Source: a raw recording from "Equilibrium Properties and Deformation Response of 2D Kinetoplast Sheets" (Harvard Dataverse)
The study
The authors purify kinetoplasts, the mitochondrial genome of the trypanosomatid Crithidia fasciculata (a sheet of thousands of interlocked DNA rings), and film them one at a time in microchannels, at equilibrium or while an electric field drives one into a constriction. The sample is cell-free.

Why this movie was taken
It is one of ten equilibrium recordings, collected to follow single kinetoplasts with no field applied; it was not chosen for any event and may be uneventful. Grey is fluorescence of the DNA dye YOYO-1 (63x/1.4 oil objective). The PDMS channel is 2 µm deep and holds the sheet face-on to the camera; its walls are not visible. The loading voltage was off and no stimulus is recorded. Single panel, 600 frames 0.08 s apart, 0 to 47.92 s, the first 48 s of a 100 s recording. Each is the mean of 4 raw frames (50 frames/s, the depositors' rate), which blurs faster motion. Field 15.6 x 9.5 µm, 0.0432 µm per pixel after 4x enlargement (raw 0.173), so fine detail is interpolated. Smoothed, fixed contrast, no registration or bleach correction. Temperature unknown.

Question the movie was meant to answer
With no field, do the kinetoplast's position, orientation, outline and brightness pattern change over time, and if so how and how fast?

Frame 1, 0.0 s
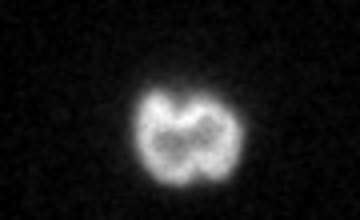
A kinetoplast is the mitochondrial genome of a trypanosomatid. In *Crithidia fasciculata*, roughly 5,000 minicircles of about 2.5 kb and a few dozen much larger maxicircles are linked into one molecular chainmail. In the cell, proteins pack this network into a compact disc; maxicircles encode rRNAs and mitochondrial proteins, and minicircles mostly encode guide RNAs for editing their transcripts. Here the proteins and the cell are gone, so linkage, DNA elasticity, electrostatic and excluded-volume repulsion, and thermal agitation should set the shape. In other work, freed kinetoplasts open into a cup-like sheet several micrometres across. With no field applied, this recording tests how such a sheet diffuses, turns and fluctuates under confinement.

The sheet starts opened out, about 4.8 by 4.4 µm, with two lobes separated by a deep notch and a shallower indentation roughly opposite. YOYO-1 reports more DNA in projection around a continuous rim, brightest along the deep notch, and less in the interior, which is dim but not empty. The bright rim probably combines a densely linked border with sheet curving up through the channel depth; the notch may be a fold or an indented edge, which one projection cannot separate. One frame cannot show whether this shape is lasting or transient.

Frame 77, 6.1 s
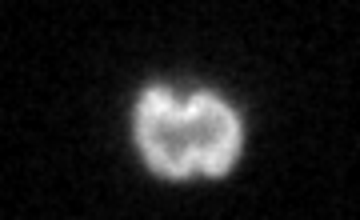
The kinetoplast jiggles and flexes without rearranging: both lobes, the deep notch and the opposite indentation last all 6 s. Thermal agitation probably drives the flexing, while the linked network or a slowly relaxing fold preserves the overall form; this interval cannot separate those two. The notch opens and narrows. Near 5 s one of its flanking lobes stands out while the other draws back as the sheet swings about 14° clockwise, but by 6.1 s most of this has reversed. Local YOYO-1 maxima along the notch and rim also shift within about a second, consistent with DNA tilting or bunching through the depth rather than being gained or lost.

The sheet wanders no more than about 0.4 µm, ends about 0.2 µm from its start and makes no clear net rotation. A free disc this size in bulk water would typically move about 2 µm in this time, so wall drag, or possibly weak sticking, probably slows it; one short path cannot decide.

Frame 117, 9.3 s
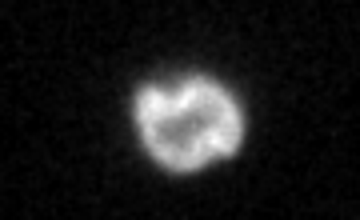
The kinetoplast turns roughly 15-20° counterclockwise, mostly gradually after 7 s, while its two indentations survive. The deep notch and the opposite indentation shift in the same rotational sense and the dim interior tilts with them, so most of this is probably rotation of the whole network by thermal torque. The network does not turn as a rigid plate, though: the smaller notch-side lobe shifts least, while its neighbour bulges outward and the opposite indentation broadens from a slit to a shallow step. Beside that step YOYO-1 brightens from about 7 s and stays bright, suggesting DNA folding or tilting there through the depth.

The turn is about what free thermal rotation could give a disc this size in 3 s, whereas its centre moves only about 0.45 µm, toward the notch side, where a free disc would typically move about 1.5 µm. Sticking across the whole face would have stopped the turn, so it looks unlikely. Wall drag, or attachment at one point, remains possible, and one small turn could still reverse.

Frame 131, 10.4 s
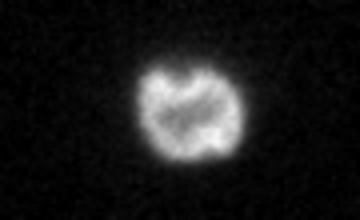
The kinetoplast now swings back, about 12° clockwise by 9.9 s, undoing much of its previous turn, and then holds that orientation. The notch, the opposite indentation and the long axis of the dim interior all shift in this sense, so the network mostly turns as one body. The reversal fits thermal torque rather than a lasting spin.

Its centre also shifts about 0.4 µm toward the notch side in 1.1 s, fairly steadily, continuing the direction of the previous 3 s at a faster pace. The smaller notch-side lobe, which earlier lagged, moves most, mainly before 9.8 s, which argues against an anchor there. The turn is about what a free disc this size could make, but the step is only about half of its typical 0.85 µm, so wall drag on translation remains likely; slight residual flow or stage drift could also contribute to the persistent direction.

The network flexes as well. The notch rounds out and its YOYO-1 maxima even out, while the opposite indentation almost levels off by 10.4 s. DNA beside it stays bright, suggesting that a fold there outlasts the dent in the outline.

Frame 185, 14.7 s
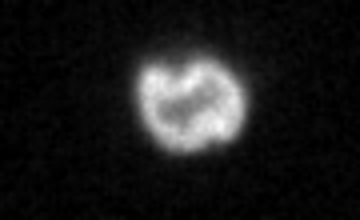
The kinetoplast keeps making small Brownian moves, and its two-indentation form recovers from a fluctuation. The opposite indentation, nearly level until about 10.6 s, slowly returns and is distinct again by 12.5 s, as if the network springs back to a preferred shape. The sheet slips back slightly, moves about 0.3 µm toward the notch side between 11.1 and 11.8 s, and then swings about 0.3 µm sideways and most of the way back by 14.7 s. This stop-start motion fits thermal diffusion better than steady flow or stage drift, although a brief disturbance could look similar.

From about 11.8 s the network also turns back roughly 10° counterclockwise, unevenly: the line joining the notch-side lobes and the opposite indentation both shift that way. The dim interior tilts more, rocks back near 14.0 s and tilts again by 14.7 s, so its change probably includes flexing of the sheet as well as rotation.

The notch narrows from a rounded bay to a V. YOYO-1 beside the opposite indentation stays bright with only slight flicker, so the folded or constrained DNA there outlasts these roughly one-second changes of outline.

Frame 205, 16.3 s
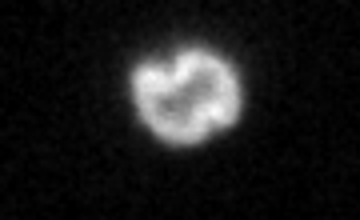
The kinetoplast takes another small step, about 0.3-0.4 µm toward the notch side. It also turns roughly 10° further counterclockwise, with much of both changes coming after 15.8 s. The line joining the notch-side lobes and the opposite indentation shift in the same sense, so the network probably turns largely as a body. Some flexing accompanies this: the larger notch-side lobe stands out further while its smaller neighbour becomes a shelf, making the notch lopsided.

This is the third sizeable step in the same general direction since 9.3 s, so slow drift or residual flow is harder to dismiss than the previous note implied. Their total is still within reach of Brownian motion.

Both indentations persist. Beside the opposite one, the YOYO-1 maximum spreads, splits and re-forms within fractions of a second. DNA there probably tilts and bunches around a fold, or a constrained part of the linked network, that relaxes much more slowly.

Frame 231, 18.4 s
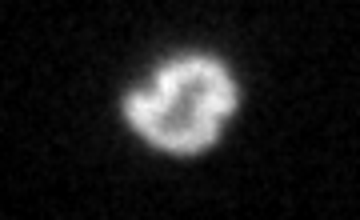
The kinetoplast makes its largest turn so far, about 25-30° counterclockwise in 2.1 s. The notch, opposite indentation, their bright flanks and the dim interior all shift in this sense, so most of it is rotation of the whole linked network. Progress is uneven: the turn nearly stalls around 17.4 s, when the interior rocks back, then resumes after 17.7 s. A free disc this size would typically turn about 20° in this time, so thermal torque remains sufficient, but one large turn cannot show how strong rotational drag usually is.

The centre first shifts about 0.3 µm toward the smaller notch-side lobe, then about 0.3 µm back against its earlier direction of travel, ending 0.4 µm away. That reversal weakens the steady drift raised last time.

The network also flexes. Its smaller notch-side lobe turns slightly further than the rest and projects as a blunt beak, while the notch opens into an angular bay. YOYO-1 strengthens along the larger lobe's notch edge, probably as DNA bunches or tilts there. Both indentations survive the turn, as expected if they belong to the network rather than to contact with a fixed wall feature.

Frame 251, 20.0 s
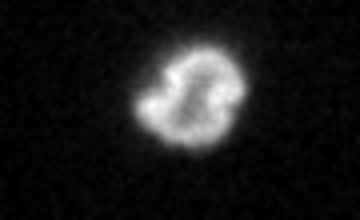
The kinetoplast keeps diffusing, moving about 0.5 µm away from its beak-like lobe, mostly after about 19.2 s. It also turns roughly 10° further counterclockwise: both indentations, the beak and the long axis of the dim interior shift in that sense, so the linked network again turns largely as a body. Counterclockwise turns since 11.8 s now total about 60°. A free disc this size would typically turn around 40° in that time, so chance remains enough, although a weak steady torque from residual flow cannot be excluded.

The sheet flexes as it moves. Its smaller notch-side lobe narrows into a nub by about 19.0 s and YOYO-1 brightens there, most clearly at 19.2 s, probably because DNA bunches or tilts through the depth. The opposite indentation is a sharper step by 20.0 s, with a bright fold beside it. Both indentations thus outlast faster changes in the lobes, supporting a slowly relaxing overall form.

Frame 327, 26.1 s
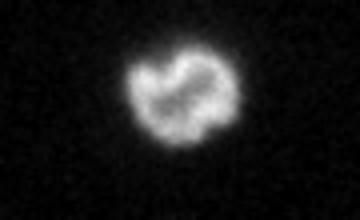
The kinetoplast reverses its turn, swinging about 30° clockwise and undoing more than half of the counterclockwise rotation built up since 11.8 s. The beak-like lobe, the opposite indentation and the long axis of the dim interior all shift in this sense, so the linked network mostly turns as a body. It turns until about 22 s, rocks partly back by 23 s, then turns again between about 24 and 25.6 s. This size fits free rotational diffusion over 6 s, and the reversal weakens the steady torque considered last time.

The centre first moves about 0.35 µm away from the beak by 21.4 s, then returns and ends about 0.35 µm from its start toward the beak side. A free disc would typically move about 2 µm in this time, so translation looks strongly slowed, while the ready turning argues against broad sticking.

The sheet also flexes. YOYO-1 concentrates in the beak at 21-22 s as the notch becomes shallow; the beak then dims and broadens while the notch reopens into a wide bay, probably through DNA tilting and spreading. The opposite indentation flattens near 23 s but returns, deepest near 25.4 s, so the overall form again outlasts these fluctuations.

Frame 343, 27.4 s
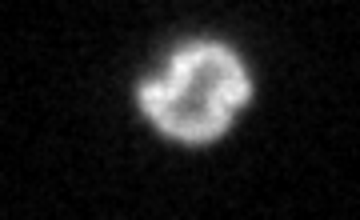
The kinetoplast swings back about 20-25° counterclockwise in 1.3 s, undoing most of the preceding clockwise turn. The beak, the opposite indentation and the long axis of the dim interior all follow, so the linked network again turns largely as a body. This is somewhat more than a free disc would typically turn in this time, but well within thermal scatter. Another reversal with no field applied favours random torque over steady spin.

Its centre moves about 0.5 µm away from the beak side, mostly by 26.9 s, while the turn runs through most of the interval and fades near 27.2 s. Even this brisk step is only about half of what a free disc would typically cover, so it does not rule out wall drag. The beak itself travels nearly 1 µm, ruling out a fixed anchor there during this interval.

The sheet also flexes: its beak narrows and YOYO-1 concentrates there by 27.4 s, probably as DNA bunches or tilts through the depth, while the notch tightens. Beside the opposite indentation, DNA gathers into a blunt hook. Both indentations persist, again pointing to a slowly relaxing overall form.

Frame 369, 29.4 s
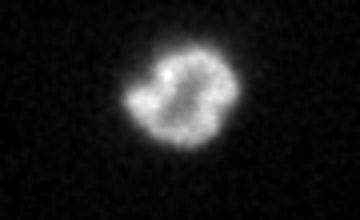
The kinetoplast now mainly translates: its centre moves about 0.5 µm toward the beak side, roughly undoing the preceding step, while its orientation stays within about 5°. The motion is stop-start, with most of it between about 27.6 and 28.8 s and the rest after 29.1 s, and a slight slip back in between. This again fits thermal diffusion better than steady flow, but the distance is less than half of what a free disc would typically cover in 2 s, about 1.2 µm. A free disc would typically turn about 20°, but so small a net turn is also common by chance and does not imply an anchor, since the beak and opposite side travel together.

The linked network carries its form along as it moves. The notch opens somewhat, and the blunt hook beside the opposite indentation softens into a shallower step as its YOYO-1 signal evens out, probably because DNA there untilts or spreads. A compact maximum on the larger lobe's notch edge softens, then stands out again at 29.4 s, so it may be transient bunching within the longer-lived fold.

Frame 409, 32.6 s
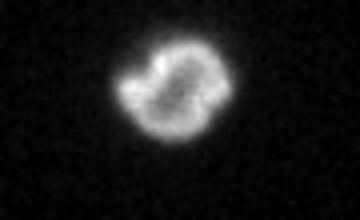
The kinetoplast steps, lingers and steps again: its centre moves about 0.3 µm toward the beak side by 30.7 s, stays within 0.2 µm of there until about 32.1 s, and then moves about 0.4 µm by 32.6 s, toward the larger notch-side lobe. Beak, rim and opposite indentation travel together, so this is whole-network translation. The net shift, about 0.5 µm, is only a third of what a free disc would typically cover, which fits the continuing impression of slowed translation. The sheet hardly turns until the last step, when it swings about 5-10° clockwise. A second quiet spell of turning is still plausible by chance, and the late step argues against lasting attachment.

The DNA keeps flexing within the same form. Beside the opposite indentation the edge sharpens into a step at 30.5 s, softens, and sharpens again by 32.6 s. YOYO-1 concentrates in the beak at 31.0 s and then spreads. The maximum on the larger lobe's notch edge softens and returns at about the same place, refining the previous note: the bunching is transient, but its site probably belongs to the persistent fold.

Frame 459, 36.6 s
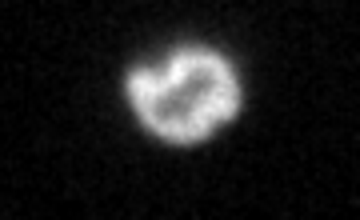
The kinetoplast rocks counterclockwise and then turns clockwise, its orientation still driven by thermal torque. After a brief clockwise dip it tips about 10° counterclockwise by 33.9 s, then swings back more than 20°, for a net clockwise turn of about 15°. The beak and the opposite indentation both follow the swing, so the linked network turns largely as a body. The long axis of the dim interior tilts somewhat more, which points to some flexing as well. This ends the quiet spell of turning and weakens any idea that rotation had become hindered further.

The centre first continues about 0.3 µm toward the notch side, reaching its farthest point yet, 2.4 µm from the start, at about 33.9 s. It then comes back about 0.6 µm, mostly after 35.3 s, and ends about 0.45 µm from where this interval began, on the side opposite the beak. A free disc would typically go about 1.6 µm in 4 s, and the reversal fits slowed diffusion better than steady drift.

By 36.6 s the dim interior narrows as the YOYO-1-rich band facing the notch broadens, probably because DNA there bunches or tilts through the depth. The maximum on the larger lobe's notch edge spreads and sharpens again at the same site, supporting a persistent fold.

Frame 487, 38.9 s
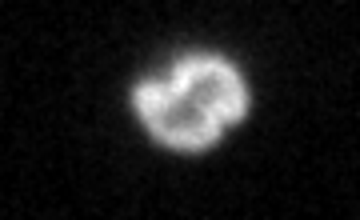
The kinetoplast deepens its opposite indentation while barely turning, so most of the visible change is flexing within its lasting form. The shallow step sharpens into a cleft by 37.4 s, varies in depth, and remains distinct at 38.9 s. The YOYO-1-rich band beside it bends inward, giving the dim interior a waist between the two indentations. This partly resolves the broad band noted last time, suggesting its DNA regathered along an existing fold or constrained part of the network. A compact maximum there at 38.2 s soon fades, as expected for transient bunching or tilting rather than DNA gain.

The centre moves about 0.4-0.5 µm away from the notch, mainly between 37.0 and 37.4 s and after 38.2 s. The beak travels with it, and net rotation is only about 5° counterclockwise. Both fit thermal motion; another brief quiet spell of turning does not require attachment. The maximum on the larger lobe's notch edge keeps its place throughout, again supporting slow shape memory.

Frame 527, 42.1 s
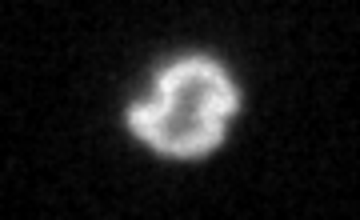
The kinetoplast turns about 15-20° counterclockwise, ending its brief quiet spell. The beak, the opposite indentation and the bright notch edge of the larger lobe swing in the same sense, so the linked network again turns largely as a body. Most of the turn is done by about 40.6 s; it pauses, then turns a little more between 41.3 and 41.8 s. That stop-start progress and its size fit thermal torque, making a developing attachment less likely.

The centre drifts only about 0.4 µm, toward the beak and away from the notch, where a free disc would typically cover about 1.5 µm. Slowed translation together with ready turning fits wall drag better than sticking.

The sheet also flexes. The deep cleft relaxes to a shallower step, and the waist of the interior is gone by 39.9 s, so that inward bending was a fluctuation of about two to three seconds. Meanwhile the beak narrows and the notch opens. At 41.0 s YOYO-1 flares for a few tenths of a second at the larger lobe's notch edge, in the beak and beside the opposite indentation at once, while the total signal stays constant. This is probably a brief compaction or tilt of the whole sheet through the depth rather than bunching at one site.

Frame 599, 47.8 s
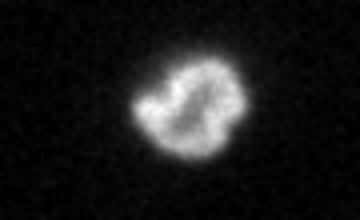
The kinetoplast rocks clockwise and back: it turns about 15° clockwise, quickly until about 43 s and then slowly to 45.8 s, and swings back about 10° by 46.9 s. It ends only about 5° clockwise of where this interval began. The beak and opposite indentation follow the swings, so the network still rotates largely as a body, while extra tilting of the dim interior indicates flexing.

The centre steps back and forth by about 0.4 µm and ends only about 0.3 µm away from the beak side, whereas a free disc would typically move about 2 µm in this time. Slowed translation alongside continued turning fits wall drag, although weak, reversible trapping remains possible.

The notch narrows, the opposite indentation sharpens and softens, and the larger lobe's YOYO-1 maximum softens at 45.0 s, then stands out again at the same site. Both indentations are present after nearly 48 s of second-scale flexing, supporting a very slowly relaxing or built-in shape.

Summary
This purified mitochondrial DNA network acts as a soft, linked sheet. Thermal forces move and bend it, while linkage, elasticity and DNA repulsion probably preserve its form. From 0 to 47.8 s it kept a YOYO-1-rich rim, a dimmer interior, a deep notch and a roughly opposite indentation, although that indentation almost levelled off for a moment near 10.4 s and then returned. The sheet moved in stop-start steps, reached 2.4 µm from its start at 33.9 s, then partly returned, ending about 1.2 µm away. It turned back and forth, with large counterclockwise swings at 16.3-18.4 s and 26.1-27.4 s and a clockwise one at 20.0-26.1 s, for a net 45-50° counterclockwise. The smaller notch-side lobe sharpened into a beak around 18 s and the notch became slightly shallower from then on, from about 0.31 to 0.26 µm, a modest lasting change beneath the faster flicker. Total YOYO-1 signal stayed constant within about 1%, so DNA was rearranged in projection rather than lost or visibly bleached.

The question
Yes, position, orientation, outline and brightness pattern all change. Position follows a random walk: typical displacement is about 0.24 µm in 1 s, 0.5 µm in 4 s and 0.75 µm in 8 s, an apparent diffusion coefficient near 0.016 µm²/s, about a tenth of that expected for a free disc this size in water. Orientation typically changes by 7° in 1 s and 15° in 4 s, about 0.009 rad²/s, roughly a quarter of the free value, with swings of 20-30° (18.4, 26.1, 27.4 s). Outline and local brightness fluctuate over fractions of a second to a few seconds, local YOYO-1 by only 2-4%; the cleft at 37.4-38.9 s softens by 39.9 s. The two-indentation form outlasts the recording, so its relaxation time is unmeasured. One path gives only rough coefficients, averaging hides faster motion, and one projection cannot separate bending from DNA redistribution.

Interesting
First, translation is slowed about tenfold but rotation only about fourfold. A more viscous buffer would slow both alike, and sticking would suppress turning, so drag from nearby walls on a sheet whose curved rim nearly spans the channel is more likely. Three other kinetoplasts in the same kind of channel diffuse at similar rates (0.010-0.018 µm²/s), including one carried steadily at about 0.45 µm/s, probably by residual flow, which cannot be stuck. High confidence in slowing, moderate in wall drag. Channels of different depth, with tracer beads to measure drift and viscosity, would test this.

Second, the brightest YOYO-1 stays almost always on the larger lobe's notch edge or in the beak. Its fading and return there (29.4, 45.0, 47.8 s) is no larger than the flicker of plain rim, so the lasting site is better supported than repeated bunching. A fold or denser linkage could hold it. In other work maxicircles concentrate at the network's edge, and simulations suggest that they tighten it like an elastic band and buckle the sheet [PMC12604670]. Labelling maxicircles while filming in three dimensions would show whether they mark the notch.

Third, the facing indentations might suggest a network caught while dividing, but this is unlikely. All three other kinetoplasts also carry a lasting notch, one with a slight facing flattening, and this sheet has the smallest projected area of the four, whereas a network that had copied its DNA should be larger. A notch looks like a common resting shape of these buckled sheets; moderate confidence. Refolding this one by flow, and comparing total YOYO-1 under identical exposure, would test it.

